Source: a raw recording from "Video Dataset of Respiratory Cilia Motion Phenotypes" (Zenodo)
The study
The authors filmed live mouse trachea pieces under different temperatures, drugs and ACE2 manipulations, to build a benchmark for software that measures ciliary motion and beat frequency and outlines ciliary areas.

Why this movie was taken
It is one of 14 control fields, not chosen for any event. Tracheas of BALB/c mice aged 6-10 weeks were cut into rings, kept in L-15 medium with 10% FBS, and imaged within 2 days at 22 C, with the ciliated edge seen from the side. Grey is label-free transmitted light (DIC, 40x with extra 2.5x) in one focal plane; there is no fluorescent marker. Single panel, 64 µm wide, 0.0998 µm per pixel. 125 frames, 8 ms apart, cover 0 to 0.992 s, the whole deposited clip; timing rests on the stated 250 frames/s. No stimulus is recorded. Pairs of raw frames were averaged, so very fast motion is blurred; camera stripes were subtracted, the image shrunk, and nothing registered. Small motionless dark specks are probably dust in the optics, and faint lines camera pattern (both inferred). The direction of the larynx is unknown.

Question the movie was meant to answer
How, if at all, do the cilia along this untreated edge move, at what frequency, and does motion differ along the edge?

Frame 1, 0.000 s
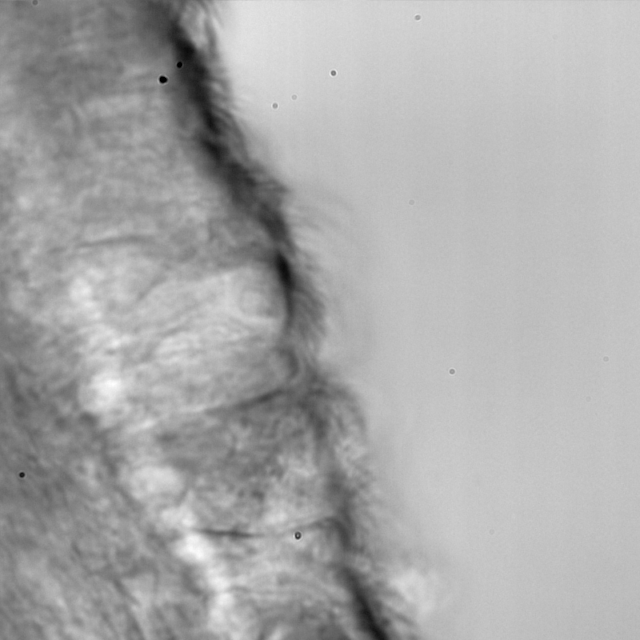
This is the airway lining of a mouse trachea in side view, where multiciliated cells normally sweep mucus and trapped particles toward the larynx. Tall epithelial cells stand side by side, some outlined by lateral borders running from the lumen into the tissue, and their cilia project from the apical surface into the medium. From other work, each cilium is a 9+2 axoneme rooted in a basal body. ATP-driven dyneins slide its microtubule doublets, and regulated sliding bends it through a fast effective stroke and a slower, more curled recovery stroke. Neighbouring cilia, coupled through the fluid, often beat slightly out of phase as metachronal waves. Cooling slows the dyneins, so at 22 C I would expect a beat below body-temperature rates, perhaps around 10 Hz, or about a dozen frames per cycle.

No stimulus is given; the test is baseline beating and its variation along the edge. The epithelium looks structurally intact, with cilia still attached. Cilia of the middle cell lean along the edge, those of the next cell arch outward, and fainter filaments reach farther into the lumen, blurred by motion or defocus. These postures could be different beat phases or fixed orientations; one frame cannot show which cilia are beating.

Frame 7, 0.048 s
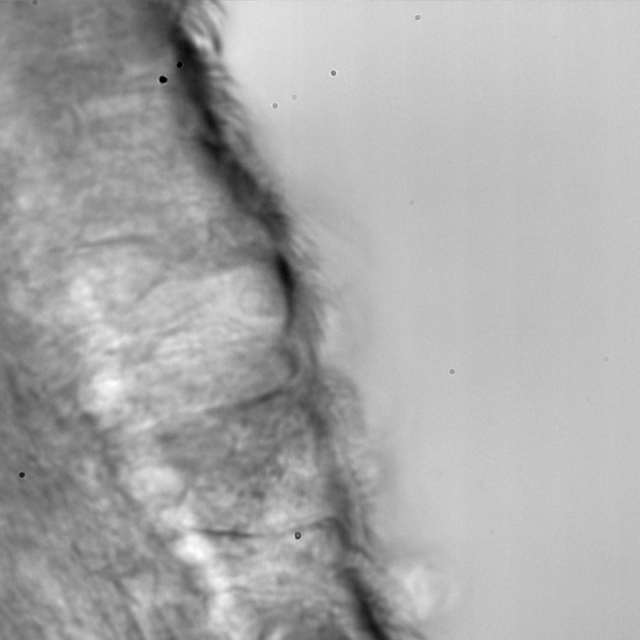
The cilia are beating: over 48 ms their bundles change shape while the cell bodies and lateral borders stay put, so the bending arises in the axonemes, presumably from dynein-driven sliding, rather than from drift of the tissue. Among the upper cells, near the middle cell, a raised tuft subsides by about 0.040 s. Farther from the middle cell, cilia that lay along the surface lift and separate, so neighbouring groups are at different points in their cycles.

The next cell moves in two parts. Its cilia farthest from the middle cell bristle outward at 0.016 to 0.032 s, then lie down as parallel strands by 0.048 s, while those nearer the middle cell still form a dome. The middle cell's cilia keep their lean almost unchanged, so they may be moving slowly or holding a posture. No group has yet returned to its starting posture, so frequency and effective-stroke direction remain open.

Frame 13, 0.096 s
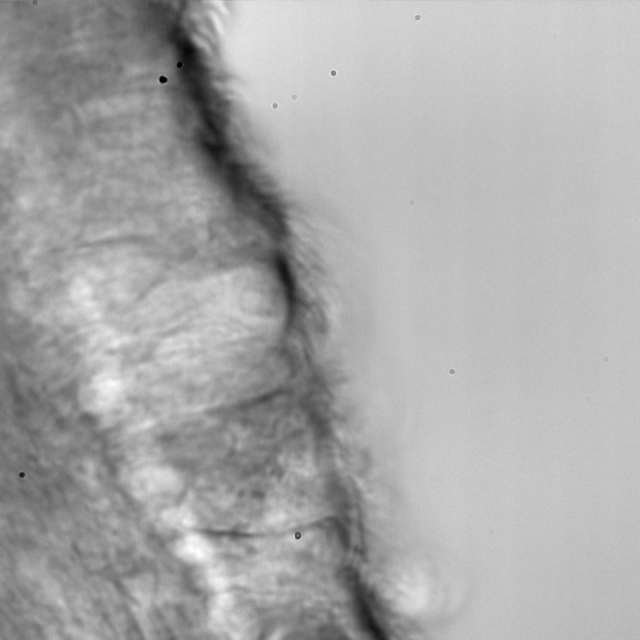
The next cell's cilia go down in sequence. Those farthest from the middle cell already lie flat at 0.056 to 0.080 s, and the dome nearer the middle cell then breaks into separate outward strands by 0.080 to 0.096 s. Lying down thus seems to pass along this cell toward the middle cell, as expected when neighbouring cilia beat slightly out of phase.

The middle cell leaves the lean it has held since the start. From about 0.072 s its bundle breaks into a compact clump and separate strands, and cilia nearer the upper cells begin to stand apart. Among the upper cells, those farther from the middle cell curl outward at 0.056 to 0.080 s.

Almost 0.1 s has passed, about one beat at the rate I expected, yet neither the middle nor the next cell is back at its first posture. The next cell's dome was a beat phase rather than a fixed shape. Both cells must be beating more slowly than 10 Hz.

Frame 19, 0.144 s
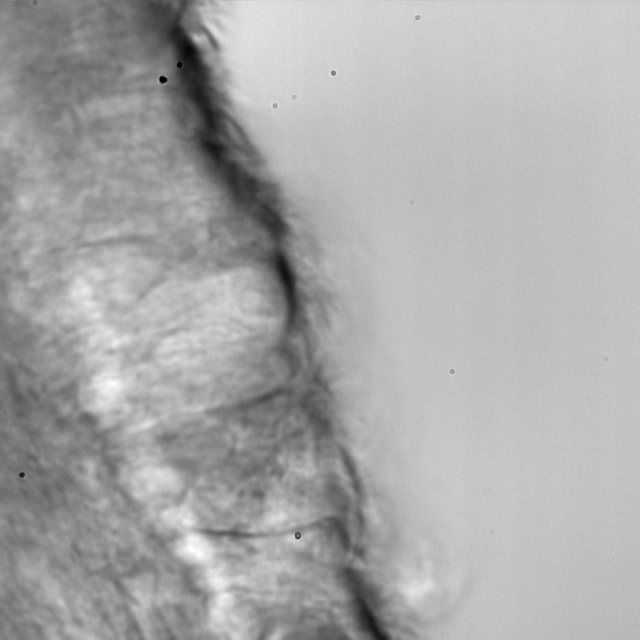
The next cell completes its lie-down. Its cilia nearest the middle cell bend over at 0.112 to 0.128 s and by 0.136 to 0.144 s form a dense bundle flat on the surface, pointing away from the middle cell. The far end went down at about 0.048 s, so the fold took some 80 to 100 ms to cross the cell, moving toward the middle cell while each cilium tips the other way.

The middle cell continues its return: its lean opens into short outward strands by 0.120 to 0.128 s. The upper cells farther along bristle faintly until about 0.120 s and then lie as long strands along the epithelium by 0.144 s, a faster fold than the next cell's. This could be the end of an effective stroke or a recovery sweep, which in other cilia keeps closer to the surface (PMC6197291).

The groups are therefore working at different tempos, and neither the middle nor the next cell has finished a cycle after 0.144 s.

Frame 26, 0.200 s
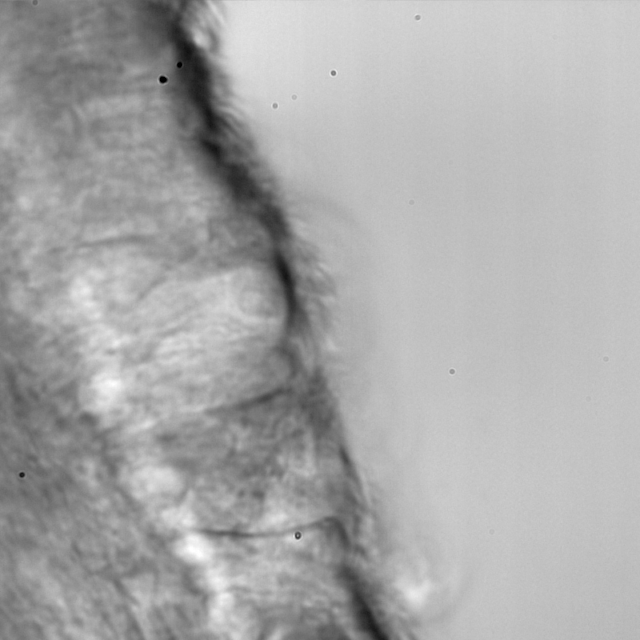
The upper cells return to a posture seen before, while the next cell rests. Cilia of the upper cells farther from the middle cell stay folded along the epithelium until about 0.168 s, then shorten and lift by 0.184 to 0.200 s. At 0.184 s they resemble their first posture, hinting at a cycle near 0.18 to 0.2 s, about 5 Hz, though one return cannot exclude chance.

The middle cell's cilia reach their most upright position at 0.184 to 0.192 s, standing out from the apical surface as separate strands. They have taken almost 0.2 s to come from the lean to here, so this cell's full cycle must be clearly longer than 0.2 s.

The next cell's cilia remain low, as a narrow dark bundle that barely moves from 0.144 to 0.200 s. Such a hold would fit a pause after one stroke, or a slow recovery close to the surface. Neighbouring cells thus differ not only in phase but apparently in rate.

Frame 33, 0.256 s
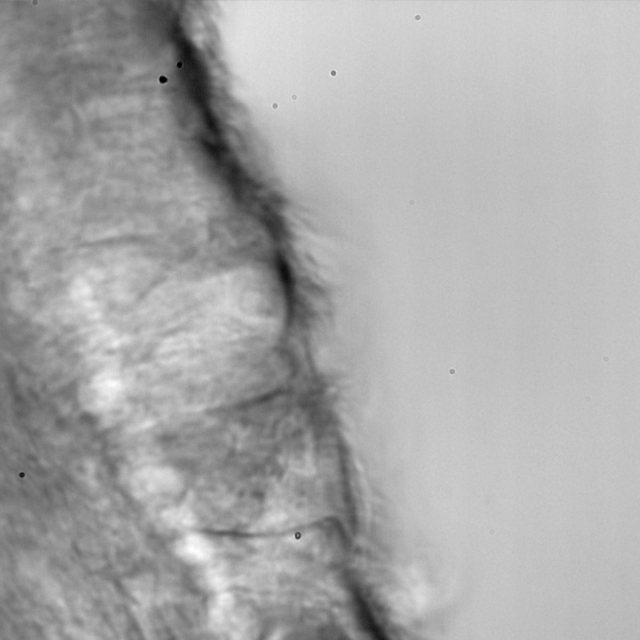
The upper cells rise into a smooth, raised arch. Cilia farther from the middle cell separate at 0.200 to 0.216 s and curve outward together by 0.240 to 0.256 s, a posture much like that near 0.05 s. This recurrence after about 0.2 s supports a beat near 5 Hz there. The smooth outline could be mistaken for another fold, but these cilia are lifted, opposite to their flat posture at 0.144 s.

The middle cell starts its next sweep: upright strands at 0.200 s begin to tip toward the next cell by 0.240 to 0.256 s. A small tuft also bristles at the border between these two cells.

The next cell's cilia stay low. The narrow bundle spreads into a flat layer about 10 µm long that hugs the surface, with a few thin strands above it. This cell has now kept its cilia down for more than 0.1 s, so its stroke is much slower than its neighbours'. Flow is not visible.

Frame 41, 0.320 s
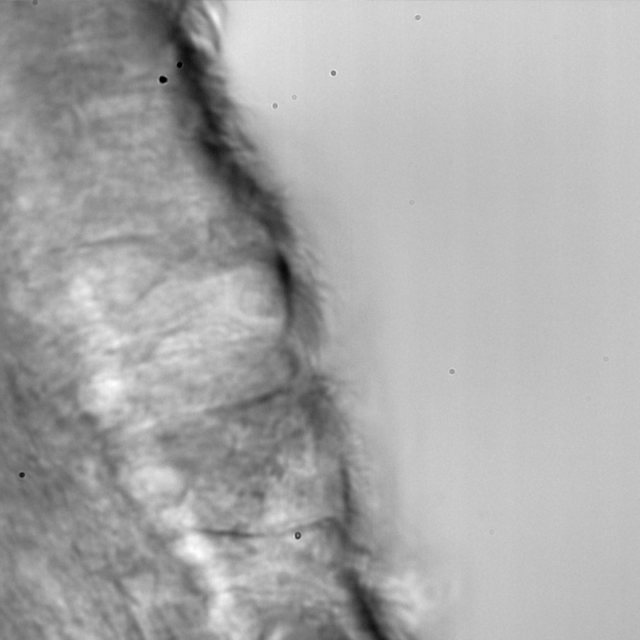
The middle cell completes its first full cycle in view. Its cilia tip toward the next cell at 0.256 to 0.288 s and gather into a dense leaning bundle by 0.304 to 0.320 s. This is the posture of the first frames, so one cycle takes about a third of a second, or 3 Hz, well below my expectation for 22 C.

Among the upper cells, the stretch closest to the middle cell raises a tuft again at 0.264 to 0.272 s, as it did at the start, suggesting about 0.26 s there. Adjacent groups therefore seem to run at different rates, which would let their relative timing drift from one beat to the next.

The next cell's flat layer persists, but its cilia nearest the middle cell begin to lift as fine strands by about 0.304 to 0.320 s. Upper and middle cells lean the same way along the edge, probably reflecting shared basal-body polarity. Whether that lean is the effective stroke stays open.

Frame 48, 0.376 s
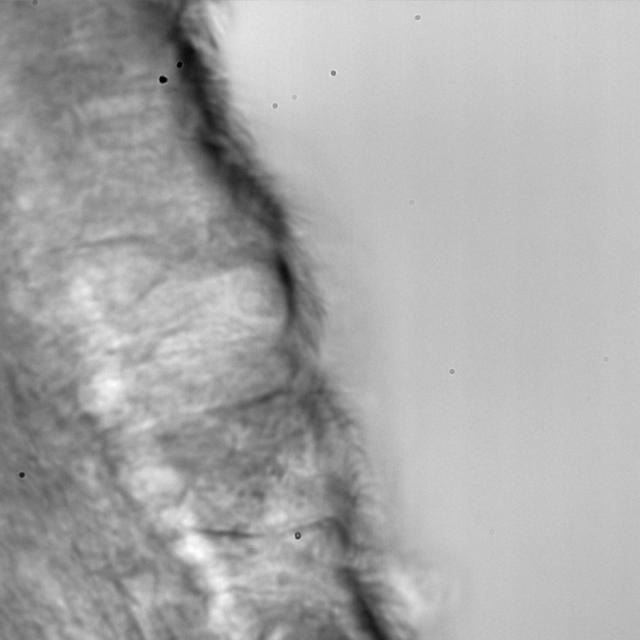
The next cell raises its cilia after its long rest. Those nearest the middle cell lift first, at 0.336 to 0.352 s, while a flat band remains only at the far end. The far cilia then bristle outward by 0.368 to 0.376 s. Rising thus runs away from the middle cell, opposite to the earlier fold, so the far cilia spend longest against the surface.

The middle cell holds its dense lean until about 0.352 s, then its bundle separates into strands that still point toward the next cell at 0.376 s. It began this cycle with a similarly slow departure from the lean, so lingering here looks like a regular part of its stroke.

The upper cells farther along lie down again at 0.336 to 0.352 s, about 0.2 s after their previous fold near 0.15 s. That supports roughly 5 Hz for this stretch, against about 3 Hz for the middle cell.

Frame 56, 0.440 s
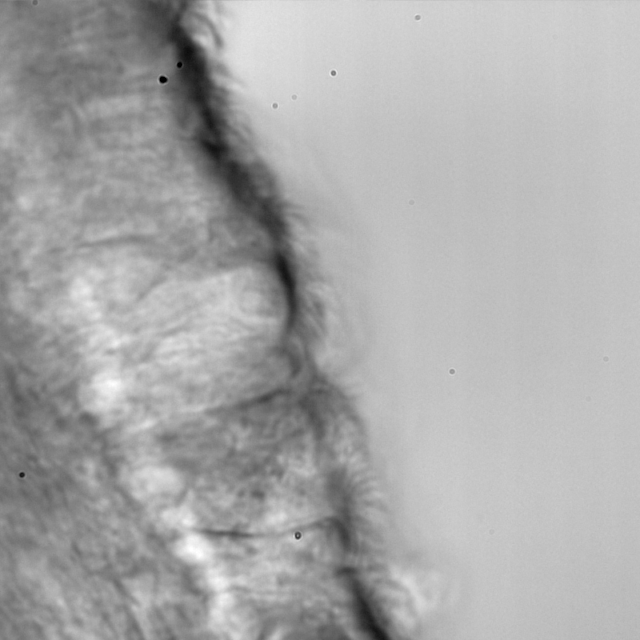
The next cell's cilia now stand fully away from the surface. Those nearest the middle cell curve together into a rounded dome, while those at the far end spread as a fan by 0.400 to 0.440 s. The shape approaches the one at the start, so a first full cycle seems close.

The middle cell's cilia still lean as separate strands at 0.376 to 0.408 s and only slowly loosen. No new upright phase separates this from the lean at 0.32 s, so it is the same stroke continuing. Among the upper cells, cilia farther along curve outward again by about 0.400 s, while those nearest the middle cell rise into a smooth mound by 0.440 s.

Beyond the next cell, the neighbouring cell sweeps long, curved cilia through the medium at 0.384 to 0.432 s, and a crest runs along its surface toward the next cell. A similar crest passed near 0.23 to 0.28 s, about 0.2 s earlier, so that cell may beat near 5 Hz.

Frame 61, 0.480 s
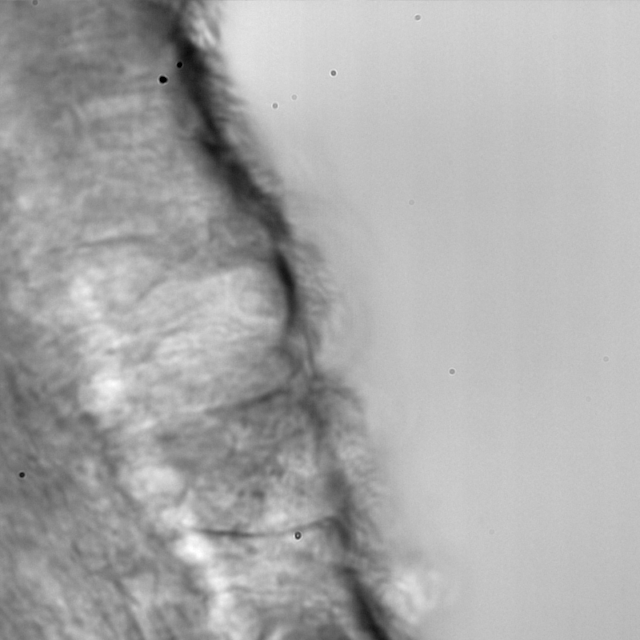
The next cell returns to its starting posture, closing its first full cycle in view. At 0.456 to 0.480 s it again has a rounded dome near the middle cell and bristling cilia at the far end, as at 0 s. One beat takes about 0.46 to 0.47 s, close to 2 Hz, of which nearly 0.2 s was spent with the cilia low.

The middle cell's cilia leave their lean and stand outward as separate strands by 0.456 to 0.480 s. Within this cell some cilia lag others, probably because its axonemes are coupled but not locked together. Among the upper cells, the smooth mound frays, and the cilia farther along curve outward at 0.472 to 0.480 s as they did near 0.27 s, again about 0.2 s apart.

Three neighbouring groups thus beat at clearly different rates. Fluid coupling, if present, is not strong enough to bring them to a common frequency. Cell borders stay fixed, and flow remains unseen.

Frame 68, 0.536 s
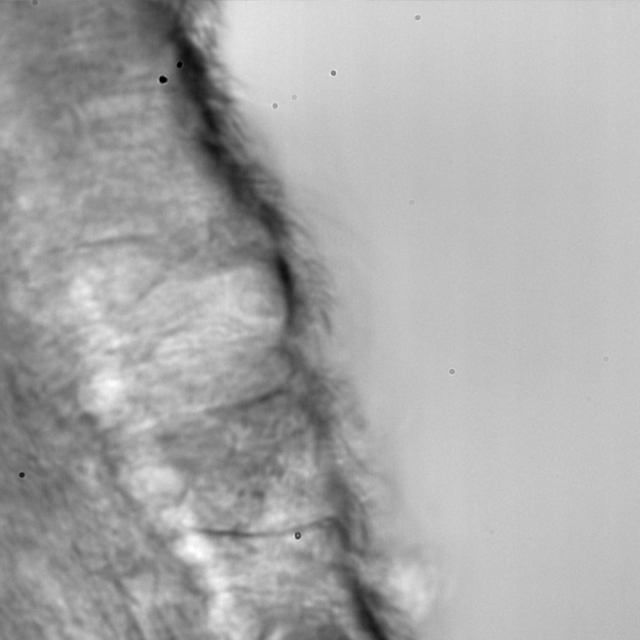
The next cell begins its second fold. Its far cilia draw into strands that lie along the surface by 0.520 to 0.536 s, while the dome nearer the middle cell sways and splits into longer strands inclined away from that cell. The same order followed the dome at the start, so this is a repeatable sequence rather than chance.

The middle cell's cilia stay outward, with tips inclined toward the next cell but no dense lean. At 3 Hz this is the expected upright half of its cycle.

The upper cells nearest the middle cell raise separate strands again at 0.528 to 0.536 s, about 0.26 s after the tuft near 0.27 s. In between, similar bristling appeared near 0.45 s, so this stretch passes through look-alike postures within one cycle, or rows at different depths overlap. Fine cilia at the border extend into the lumen. Posture at one instant is therefore a weak phase marker here, and repeats of the whole pattern are safer.

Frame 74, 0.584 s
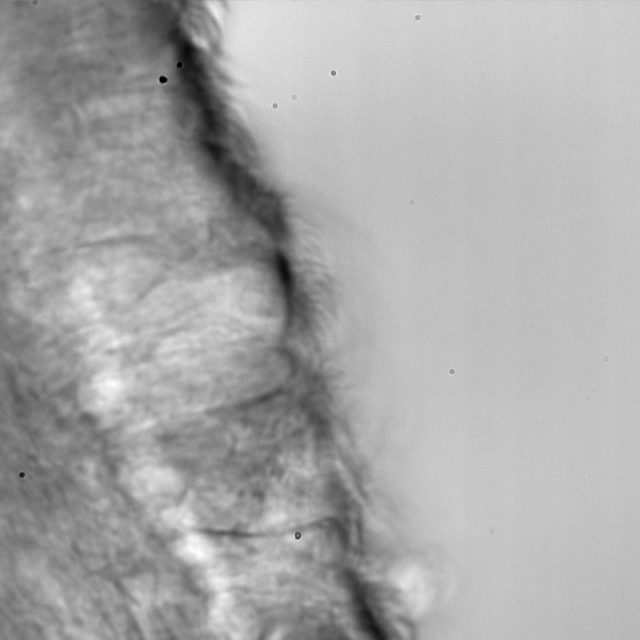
The next cell's fold spreads toward the middle cell for a second time. The strands of its former dome shrink and bend over at 0.544 to 0.568 s, and by 0.584 s they lie as long strands along the surface, much as at about 0.12 s. With the far end already down, nearly all of its cilia are now approaching the surface.

The middle cell's cilia remain a fan of fine, curved, outward strands, comparable to its upright phase near 0.2 s, with tips inclined toward the next cell.

The upper cells farther along settle into a smooth sheet by 0.576 to 0.584 s, repeating the flat posture of about 0.16 and 0.36 s; roughly 0.2 s between repeats keeps this stretch near 5 Hz. Nearer the middle cell, strands at 0.544 to 0.552 s give way to a compact, blunt mound by 0.584 s, while long strands reach out at the border. This local handover could be a short metachronal lag, but a wave from the upper into the middle cell is not established.

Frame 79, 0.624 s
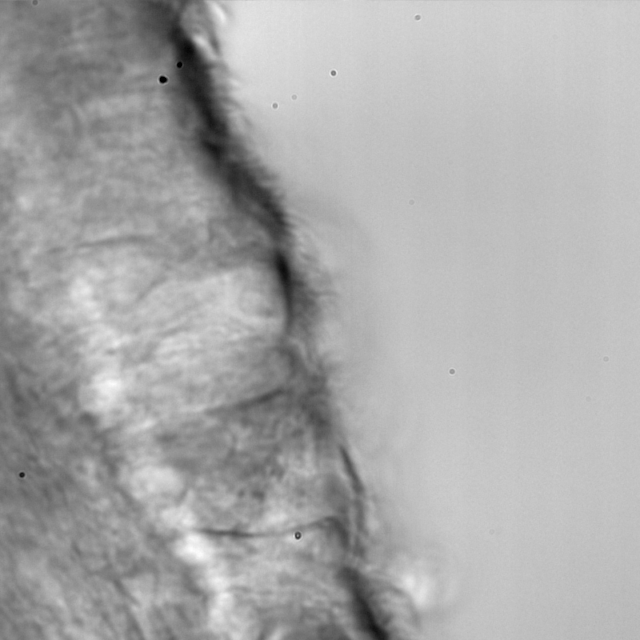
The next cell lays its last cilia flat. Its loose strands gather by 0.592 to 0.608 s into a dense, narrow bundle on the surface, matching its posture at 0.144 s. The repeat after about 0.47 s confirms a beat near 2 Hz. From the far end lying down at about 0.52 s to this bundle took some 80 ms, similar to the first fold, so the cell repeats both its rate and its internal delay.

The middle cell's cilia are still upright, with short, separate tips, and show no lean. Given its cycle of about a third of a second, its next lean is due only about now.

The upper cells' smooth sheet and mound fray at 0.592 s, and short, outward-pointing strands line these cells by 0.616 to 0.624 s, starting another cycle. Rising over about 32 ms, against 16 to 24 ms for the fold before 0.144 s, could mark recovery, but shape alone cannot prove it.

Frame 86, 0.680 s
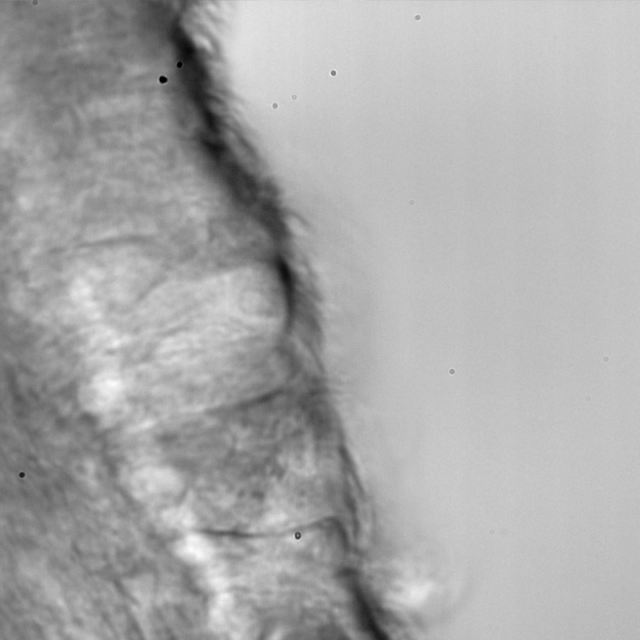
The middle cell carries out its next sweep, on time for a 3 Hz beat. Its cilia point outward at 0.632 s, thicken and tip toward the next cell by 0.640 to 0.656 s, and lie over as a leaning bundle at 0.664 to 0.680 s. The last dense lean was near 0.32 s, so the interval is again about a third of a second.

The upper cells' far cilia bristle until about 0.656 s, then lengthen and fold along the epithelium by 0.680 s. That is only about 0.1 s after their previous flat posture, half the usual interval, so this stretch is less regular than the middle and next cells. At the border between the upper and middle cells, curved strands still reach into the lumen at 0.680 s although the middle cell has already leaned over.

The next cell's bundle stays flat throughout, as in its first rest. Because these groups have different periods, their relative timing shifts from beat to beat, and no fixed order between them should be expected.

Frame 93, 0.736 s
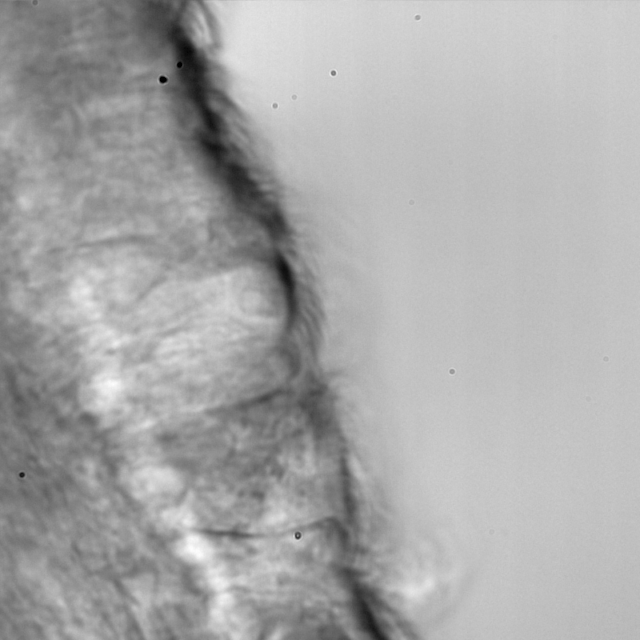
The middle cell lingers in its lean. The bundle stays dense until about 0.704 s, then resolves into separate strands by 0.712 to 0.728 s that still lie toward the next cell at 0.736 s. It stayed over in the same way after 0.32 s, so a prolonged lean is a regular part of this cell's stroke. The cilia may pause there, or begin a slow recovery close to the surface; the frames do not separate these.

The next cell is also in its low phase. Its narrow bundle broadens between 0.688 and 0.736 s into a flat layer about 10 µm long, as it did near 0.256 s, 0.47 s earlier.

The upper cells' far cilia lie flat at 0.680 to 0.688 s, separate by 0.696 s, and bend into loops and longer strands by 0.720 to 0.728 s. These postures change too fast and too variably to count beats one by one, and offset rows at different depths may overlap. Beating thus remains locally patterned, not synchronous along the edge.

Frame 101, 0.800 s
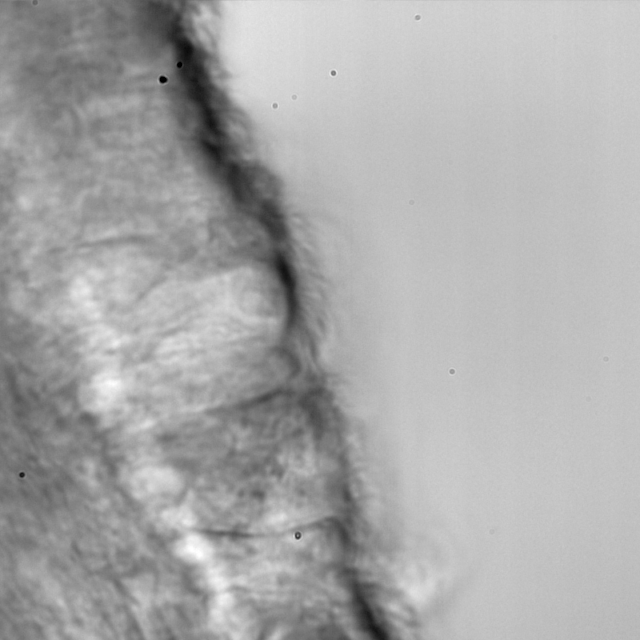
The next cell starts to rise again. Its cilia nearest the middle cell lift from about 0.752 s, the flat band shrinks toward the far end by 0.768 to 0.784 s, and short bristles line much of the cell by 0.800 s. The order matches the first rise, from the middle-cell side outward, about 0.46 s earlier.

The middle cell has not begun a new stroke: its separate strands remain inclined toward the next cell from 0.736 s and only loosen by 0.800 s, the slow part of its cycle.

Among the upper cells, the stretch nearest the middle cell bunches into a blunt mound by 0.800 s. Similar mounds or tufts stood there near 0.01, 0.28 and 0.54 s, so its pattern repeats about every 0.26 s, near 4 Hz. Weaker look-alikes about 0.09 s apart could be intermediate postures, overlapping rows, or some cilia beating near 11 Hz. The far upper cilia pass low at 0.768 to 0.776 s and then bristle, again less regularly. Net flow remains unseen.

